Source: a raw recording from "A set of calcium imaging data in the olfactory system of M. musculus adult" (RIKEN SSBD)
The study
The authors use in vivo two-photon GCaMP imaging in adult mice to compare activity during nasal airflow and during odors at several dilutions, in sensory neurons, their axon terminals and mitral/tufted cells.

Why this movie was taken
It is one trial of a concentration series (octylamine, 'Pna' and blank trials) in a living, tracheotomized mouse. Odor: octylamine 1:8100 (inferred from the file label). Target: olfactory bulb mitral/tufted cells expressing GCaMP3 (brighter when calcium rises), inferred to be dendrites in glomeruli. Artificial sniffing, one cycle per 0.6 s (inferred). Both panels show the same 509 x 24 µm strip, 0.66 µm per pixel, enlarged 3x. Top: fluorescence, lightly smoothed. Bottom: dF/F against the mean of 48-53 s, blurred by 4 µm: black no change, red +30%, yellow +80%, white +150% or more, blue -25%, cyan -50%. 207 frames, 0.106 s apart, each the mean of 3 scans, from 48.0 to 69.8 s of a 73 s recording. Stimulus times are not recorded; odor onset at about 55 s is an estimate from sampled trials of the series, and odor end is not given. No motion or bleaching correction; detector offset not subtracted.

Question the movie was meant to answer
Does fluorescence along the strip change when this odor dilution is given, and if so where, when and in step with the sniff cycle or not?

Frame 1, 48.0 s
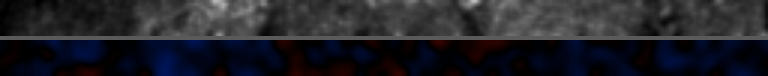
The strip most likely cuts through several neighbouring glomeruli of the olfactory bulb, where mitral and tufted cells spread their apical dendritic tufts. Each glomerulus collects axons from sensory neurons that express one odorant receptor. Those axons release glutamate onto the tufts, while periglomerular and other interneurons restrain both sides of the synapse. GCaMP3 in the tufts reports the calcium that enters with synaptic input and spikes, smoothed over hundreds of milliseconds.

The mouse breathes through its trachea, so the experimenter controls nasal airflow, here about one sniff per 0.6 s. In other work, airflow alone drives many sensory neurons mechanically, so mitral/tufted cells can lock to the sniff before any odor arrives. A dilute amine could then add excitation, recruit inhibition or shift the timing of firing in selected glomeruli.

At present the tufts appear to be at rest, before the estimated odor onset. Resting GCaMP3 fluorescence fills textured neuropil domains roughly 100 µm wide, a plausible glomerular size, parted by darker gaps that could be glomerular borders or vessels. Calcium lies close to baseline, with only weak, patchy rises and dips and no domain active as a unit. One frame cannot separate noise or slight tissue movement from a phase of the sniff cycle.

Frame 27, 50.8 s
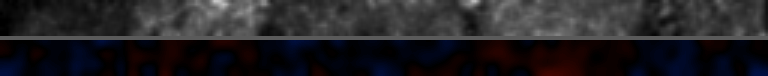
The bright glomerulus is already rising and falling in calcium as a unit, well before the estimated odor onset, so "at rest" in my first note was too simple. Its tufts swing regularly between roughly 10% below and 10% above baseline, with highs near 48.2, 48.8, 49.4, 50.0 and 50.6 s. That is one swing per 0.60 s, the inferred sniff cycle, so nasal airflow is most likely pacing the receptor-axon input that its sister mitral/tufted cells share.

The same beat appears at about 7-10% peak to peak in the dim domain and the large middle domains, but hardly at all in the far-end domain (about 2%). In other work, airflow excites the sensory axons of about half of all glomeruli, to a degree that varies between glomeruli [PMC13116878], which would explain such unequal swings. The first middle domain crests about 0.04 s before the bright one, a small but steady offset that could reflect different receptor timing. Tissue shift is unlikely, since the texture holds its position to within about 0.1 µm.

At 50.8 s the bright glomerulus is partway down from its last high, and the second middle domain, which crests slightly later, is still faintly raised.

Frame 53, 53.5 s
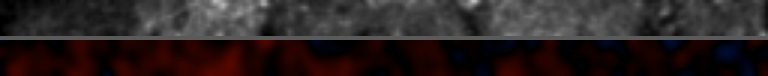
The bright glomerulus keeps swinging above and below its baseline once per 0.60 s sniff, before the estimated odor onset, so this is most likely airflow-driven rather than odor-evoked activity. Its tufts crest near 51.2, 51.8, 52.4, 53.0 and 53.6 s and sink between them to about 5-12% below baseline, so the full swing stays near 15%. The highs themselves drop from about 9% to 4-6% above baseline, and the cycle average dips a few percent near 52.6 s, a slow drift in excitability or background input on top of the sniff beat.

The dim domain and both large middle domains rise and fall at the same moments with about half the amplitude, so the drive is shared across several receptor types and is strongest in this one. The far-end tufts instead drift up by about 7% near 51.5-51.7 s without following the beat, possibly spontaneous activity; their receptor is probably little moved by airflow.

Small focus shifts could add to the common swing, but the fixed texture and the small timing differences between domains argue against focus alone.

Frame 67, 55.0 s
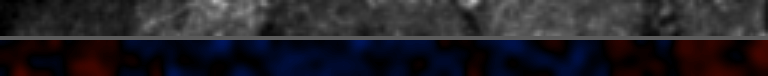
The tufts are still cycling with the sniff, and none shows a sustained rise that would mark an odor response by the estimated onset. The bright glomerulus crests at about 5% above baseline near 53.6, 54.2 and 54.8 s and sinks to about 8% below at 53.9 s and 11% below at 54.5 s, before slipping back to baseline at 55.0 s. The spacing is again 0.60 s, and the swing is as large as at the start of the recording, so airflow-driven input is neither adapting nor fading over these seven seconds.

The dim domain and both middle domains dip weakly at the same moments. The lows probably reflect calcium clearing between airflow-driven bursts, perhaps helped by interneuron inhibition. The far-end tufts stay within about 4% of baseline.

The sharp amplitude step at the bright glomerulus's border overstates how separate its drive is, because unsubtracted detector offset shrinks dF/F in dim domains.

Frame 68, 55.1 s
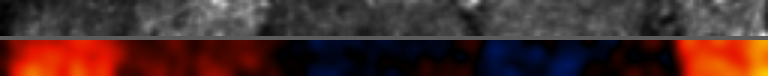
Two glomeruli at opposite ends of the strip, roughly 400 µm apart, have suddenly been excited together, most likely by the first odor-laden sniff. The tufts of the dim domain go from about 2% above baseline at 55.0 s to about 32% one frame later, and those of the far-end glomerulus from about 4% to 40%, with about 50% at its edge. Both are well beyond the earlier swings. The jump falls about 0.3 s before the next airflow crest would be due, near the low point of the sniff cycle, when new input would be expected to start. Calcium rises across each whole domain and stops at its border, as expected if each receptor's axons drive all their sister tufts in a near-synchronous burst.

The bright glomerulus, which had the clearest swings before odor, reaches only about 10% above baseline, within its usual range. The second middle domain is about 5% low and the first near baseline, so inhibition is not established. This selectivity argues against focus shift or airflow alone, and the dim domain now behaves separately from its bright neighbour. The timing fits the estimated onset, but later sniffs must show whether the response repeats.

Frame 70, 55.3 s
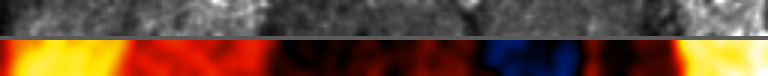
The odor-driven burst is still building: calcium keeps climbing in both responding glomeruli, and the bright glomerulus has now joined them. Over about 0.2 s the dim domain's tufts go from roughly 30% to 75-80% above baseline, and the far-end tufts from about 40% to 100%, more at the edge. The climb probably combines continued receptor-axon input and spiking with GCaMP3's slow response, so its slope does not show firing rate directly.

The bright glomerulus climbs from about 10% to 28%, nearly three times its pre-odor highs, so it too is now answering the odor. It rises almost equally across its whole width rather than fading from the shared border, which suggests its own, weaker or later drive more than stray light from its neighbour.

One middle domain, about 65 µm wide, stays roughly 7% low, while a narrow strip of tissue at each of its edges rises by about 10%. Local inhibition is possible, but the dip is no deeper than this domain's pre-odor lows.

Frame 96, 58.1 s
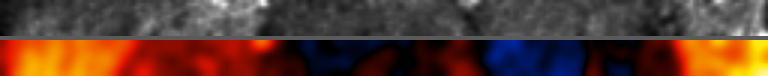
The odor response has peaked and is settling to a lower level, at a different pace in each glomerulus and sniff by sniff. The far-end tufts peak near 55.7 s at about 145% and the dim domain at about 113%. From then on both refill and drain every 0.60 s, with shrinking highs at 56.4, 57.0 and 57.6 s (far end about 110, 87 and 71%; dim domain 96, 76 and 68%) and lows that sink to about 40% by 58.0 s. The bright glomerulus holds about 50-60% until 56.5 s, then drops to 15-20%, with its sniff ripple fading as it falls.

Receptor adaptation and presynaptic inhibition of the axons probably trim the drive, while the repeated bursts suggest that odor is still acting at each sniff.

The second middle domain sits about 2-9% low until 57 s, then 10-13% low, and its 9% sniff swing shrinks to 4% or less. Slow drifts of that size also occur in a blank trial, but there the swing persists, so losing the beat is the better sign of suppression. Inhibition through interneurons or weakened airflow drive of its axons could do this. Focus drift is less likely, since the first middle domain keeps its beat.

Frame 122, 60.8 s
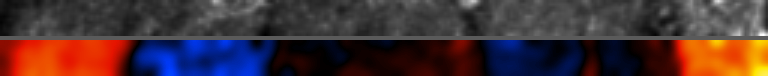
The bright glomerulus has switched from excitation to sustained suppression, while the two strong responders stay excited. Its tufts fall through baseline near 58.6 s, are about 10% low by 59.0 s and 19-20% low by 60.3-60.8 s. That is below its pre-odor lows, and its sniff swing has shrunk from about 16% to 4-5%, so the tufts have nearly lost the airflow beat as well as their average calcium.

This double loss fits a fall in excitatory drive, through adapted or suppressed sensory neurons or presynaptic inhibition of their axons. In other work, suppressed mitral/tufted calcium was nearly always accompanied by reduced glutamate input in the same glomerulus [PMC8059884]. Direct inhibition of the tufts could still contribute. The drop ends at the glomerular borders, though a few thin processes crossing the neuropil stay near baseline, so not every labelled dendrite is equally suppressed. Bleaching or focus drift is less likely, since neighbouring domains do not follow.

The dim domain and far-end tufts burst at every 0.60 s sniff, between about 30 and 50-60% and between about 40 and 65%. Relative to the first middle domain they crest nearly 0.1 s earlier than the dim domain's airflow swings did before odor, and they are no longer shrinking much. The second middle domain stays 5-14% low, perhaps easing.

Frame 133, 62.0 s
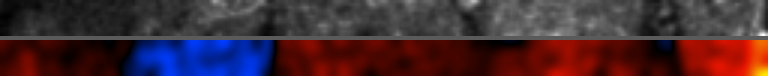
The odor drive to both strong responders has most likely just ended, although the sniffs continue, and the middle domains are released from suppression. The dim domain and far-end tufts burst once more, to about 48% and 70% above baseline at 61.2 s. At the next sniff, due near 61.8 s, the far-end tufts only pause near 34% and the dim domain keeps falling; by 62.0 s they are down to about 24% and 6%. A burst is missing, so the odor-evoked input probably weakened abruptly. Gradual adaptation is less likely, as the preceding bursts were steady.

That sniff did arrive, because the first middle domain rises to about 12% at 61.9 s. The second middle domain's deficit eases from 61.5 s and becomes a rise of about 14% at 62.0 s. Airflow is probably exciting these tufts again as odor-evoked suppression lifts, with perhaps a brief rebound. Their opposite course to the responders argues against a common focus shift.

The bright glomerulus remains about 22% low, so its suppression outlasts the strong excitation elsewhere, suggesting slower inhibition or receptor adaptation.

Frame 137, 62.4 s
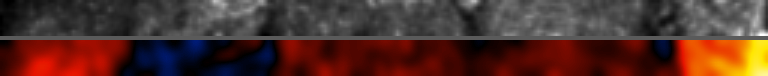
Another burst of sniff-paced input has arrived after the odor drive collapsed. Both strong responders keep losing calcium until 62.2 s, with the dim domain at baseline and the far-end tufts about 14% above it. They then turn up together at 62.3 s, and by 62.4 s reach roughly 22% and 48%. Both exceed their pre-odor swings, so airflow alone in its earlier state does not explain it; residual odor carried in by the sniff, renewed delivery or lasting after-excitation of the sensory neurons are all possible.

The bright glomerulus joins the same upturn, going from about 24% low to 3% low, with patches near baseline. Its tufts can therefore be strongly driven again, more than at any sniff during the suppression; one burst does not show that suppression is ending.

The middle domains drain to about 4-6% above baseline at 62.2-62.3 s and rise again to 11-12% by 62.4 s, so they are no longer suppressed and follow the sniff. Since the sniff of 61.9 s was visible in them, the responders' long gap since 61.2 s was not a missed sniff but one that drove them only weakly.

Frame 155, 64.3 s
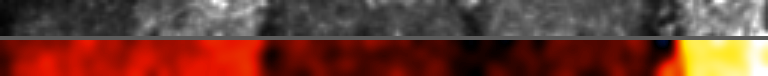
The bright glomerulus comes out of suppression burst by burst, as the tufts in all the responding glomeruli rise and fall together with the sniff. Highs at 62.5, 63.1, 63.7 and 64.3 s, with lows between, give the same 0.60 s period as before odor.

In the bright glomerulus both levels climb: successive highs go from about 3% below baseline to roughly 12%, 22% and 29% above, and lows from about 14% below to 5% above. Its swing is back to nearly 20%, slightly larger than before odor, and the last high clearly exceeds its pre-odor range. Restored receptor drive, fading inhibition or some rebound could do this.

The far-end tufts also strengthen, with highs rising from about 57% to nearly 100%, while the dim domain's highs stay near 25-32%. These unequal trends argue against a common focus change. Both now crest close to the first middle domain, losing the early timing they had during the main odor response. The bursts have thus returned to the timing of airflow, as if each sniff now acted on sensory neurons left excitable or still holding a little odor. Continued delivery at a different timing cannot be excluded.

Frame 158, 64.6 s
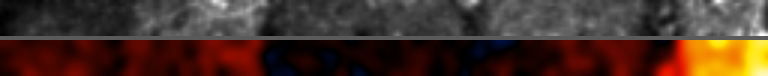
The tufts are in the off-phase of a sniff-paced burst: calcium drains from all the responding glomeruli together as receptor-axon input pauses. The decline is smooth over about 0.3 s, half of the 0.60 s cycle. The dim domain falls from about 25% above baseline to 8%. The far-end tufts hold near 90-100% until 64.4 s, then drop to about 60%. Their large remainder probably means that GCaMP3 and calcium clear too slowly to empty between sniffs, though longer or stronger input there would look similar.

The bright glomerulus falls from about 29% to 11%, mostly staying above baseline. This is a higher low than the last, so its recovery from suppression holds even between bursts, probably through fading inhibition or restored drive.

The first middle domain returns to around baseline, with patchy dips no larger than noise, while the next stays faintly raised; neither shows renewed suppression.

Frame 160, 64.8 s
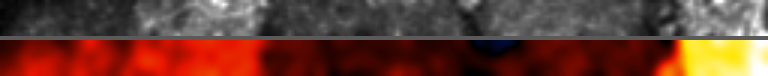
The next sniff-paced burst has begun, and receptor-axon input is again loading calcium into all the responding tufts together. The turn comes right after 64.6 s, about 0.3 s after the last high, so the rise falls where the 0.60 s cycle predicts, with its peak at or just after this moment.

Over 0.2 s the bright glomerulus climbs from about 11% to 31% above baseline, already matching or slightly passing its previous high. Its recovery is therefore still building, through restored drive or fading inhibition. The far-end tufts refill from about 60% to 94%, starting from calcium left over from the last sniff.

The dim domain climbs only slightly by 64.7 s, then reaches about 22% in the same frame as its bright neighbour's high. Any lag between them is shorter than a frame, so a difference in input timing is not established. The middle domains edge up only to about 8-9%, with the step kept at the bright glomerulus's border, so the drive remains glomerulus-specific.

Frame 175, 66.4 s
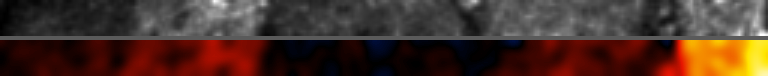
The tufts are still driven sniff by sniff, and only the dim domain is clearly losing strength. All three responding glomeruli crest together near 64.9, 65.5 and 66.1 s and sag near 65.2, 65.85 and 66.4 s, as a 0.60 s cycle predicts. The dim domain's highs slip from about 22% to 21% and 19%, with lows near 6-7%, a slow fade that receptor adaptation or odor clearance could produce.

The far-end tufts reach about 96-100% at each high and drain to about 55-65% at each low, so the calcium carried over between sniffs hardly changes. The bright glomerulus edges up from about 31% to 35% at its highs, with lows of 13-16%. Its recovery is nearly complete and shows no renewed suppression, and its swing of nearly 20% is slightly larger than before odor.

The dim domain and its bright neighbour crest in the same frames, so receptor input seems to reach both within about 0.1 s. The middle domains follow the same beat in a band from near baseline to about 17% above it, the second one holding slightly higher, as if airflow drives them at least as well as before odor.

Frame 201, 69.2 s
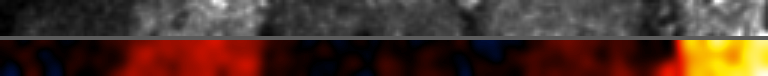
The sensory input still arrives once per 0.60 s sniff, and the bursts now shrink slowly in every responding glomerulus, most nearly to nothing in the dim domain. Its highs step down from about 14% to 12, 10, 8 and 6% above baseline between 66.7 and 69.1 s, and its lows reach baseline, so it is returning to its pre-odor swing. Receptor adaptation or clearance of residual odor probably weakens this input first.

The other two responders fade less. The bright glomerulus's highs slip from about 33% to 26% and its lows from about 15% to 9%. The far-end tufts go from highs near 92% and lows near 60% to highs near 78% and lows near 50%, so each sniff still loads them strongly while slightly less calcium carries over. A shared fall in odor or after-excitation fits this better than a failure of airflow, because the swing itself, about 20% in the bright glomerulus, is kept.

The first middle domain swings around baseline and the second stays slightly raised, drifting down towards baseline by 68.9 s. Suppression has not returned.

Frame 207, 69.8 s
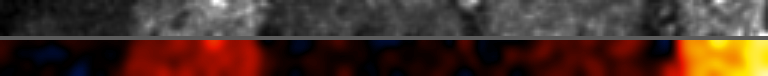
The tufts go through one complete sniff-paced cycle, with 0.6 s between highs at 69.1 and 69.7 s, the same period as before odor. Calcium drains until about 69.4 s, then rebounds sharply at 69.6 s as receptor axons probably fire again. The bright glomerulus goes from about 21% above baseline at 69.2 s to 6%, up to 25%, and is easing again. The far-end tufts swing from about 70% to 50% and back to 72%, so they never empty between sniffs.

The dim domain dips about 3% below baseline and turns up with its neighbour, but reaches only about 4% before fading. Its swings are back to pre-odor size and level, so probably airflow alone now drives it. The nearer middle domain dips weakly and briefly, with the sniff, which is not a return of sustained suppression.

The recording ends with two glomeruli still elevated, from persistent odor drive or lasting after-effects; without an odor-off time, these cannot be separated.

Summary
Each glomerulus gathers axons expressing one odorant receptor, and the mitral/tufted tufts there turn that input, shaped by interneurons, into the calcium GCaMP3 reports. Before odor (48-55 s) the tufts, most clearly in the bright glomerulus, swung by about 15% peak to peak once per 0.60 s, probably with nasal airflow. At 55.1 s the dim domain and the far-end glomerulus, about 400 µm apart, were excited together, peaking near 55.7 s at about 113% and 145%, then settling to bursts at every sniff. The bright glomerulus rose to about 60%, then fell to about 20-24% below baseline by 60-62 s and nearly lost its sniff swing. One middle domain sat about 5-14% low until 61.5 s, also with a weakened beat, probably through lost airflow drive or interneuron inhibition. The strong responses collapsed at 61.3-62.2 s while the sniffs went on, then bursts returned from 62.3 s. The bright glomerulus recovered to highs near 35% by 66 s. By 69.8 s the dim domain was near baseline, while the far-end tufts still cycled at 50-70%.

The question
Yes: fluorescence changes, selectively by glomerulus, and in step with a 0.60 s cycle. 55.1 s shows two excited domains beside unresponsive ones, 62.0 s shows the bright glomerulus suppressed while others are raised, and 69.8 s shows two still elevated. The 0.60 s beat runs through the whole recording and accounts for about 90% of the bright glomerulus's fluctuations about its slow trend before odor. It continues at each odor-driven burst. In a blank trial of the series the strip beats at the same period and drifts slowly by about 10-17%, but shows nothing like the excitation here or the loss of the bright glomerulus's swing. Small level changes, such as the middle domain's deficit, are therefore weaker evidence than the lost beat. Octylamine at 1:300 excites the same two domains at the same moment, so the odor is the likely cause. Without an airflow trace, the absolute phase in the sniff remains unknown, and lingering odor cannot be separated from after-effects.

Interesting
1. The bright glomerulus passes from excitation to suppression, with its sniff swing cut from about 16% to 4-5%, then to above-baseline bursts of full size. Lost excitatory drive, from receptor adaptation, odor-suppressed receptors or presynaptic inhibition, would remove both average and beat; elsewhere, suppressed mitral/tufted calcium usually accompanies reduced glutamate [PMC8059884]. I am confident of the sequence, not the cause. Imaging its sensory axon terminals, then blocking GABA-B receptors, would separate lost input from local inhibition.

2. The responders collapse by 62.2 s and burst again at 62.3-62.5 s. A missed sniff is ruled out, because the middle domains crest on time at 61.9 s. Odor offset followed by airflow acting on residual odor or still-excited neurons fits best, and the series' other odor trials also fall between about 61 and 63 s. A recorded valve signal and a photoionization detector would decide.

3. Odor shifts when in the cycle the tufts crest. From about 57 to 61 s the dim domain crests nearly 0.1 s earlier, relative to the first middle domain, than before odor, and it returns to airflow timing afterwards; the far-end tufts are also later after 62.4 s than during odor. The shift is only about one frame and the indicator is slow, so confidence is moderate, and it is smaller at 1:300. Faster line scans with airflow recording across dilutions would test it.

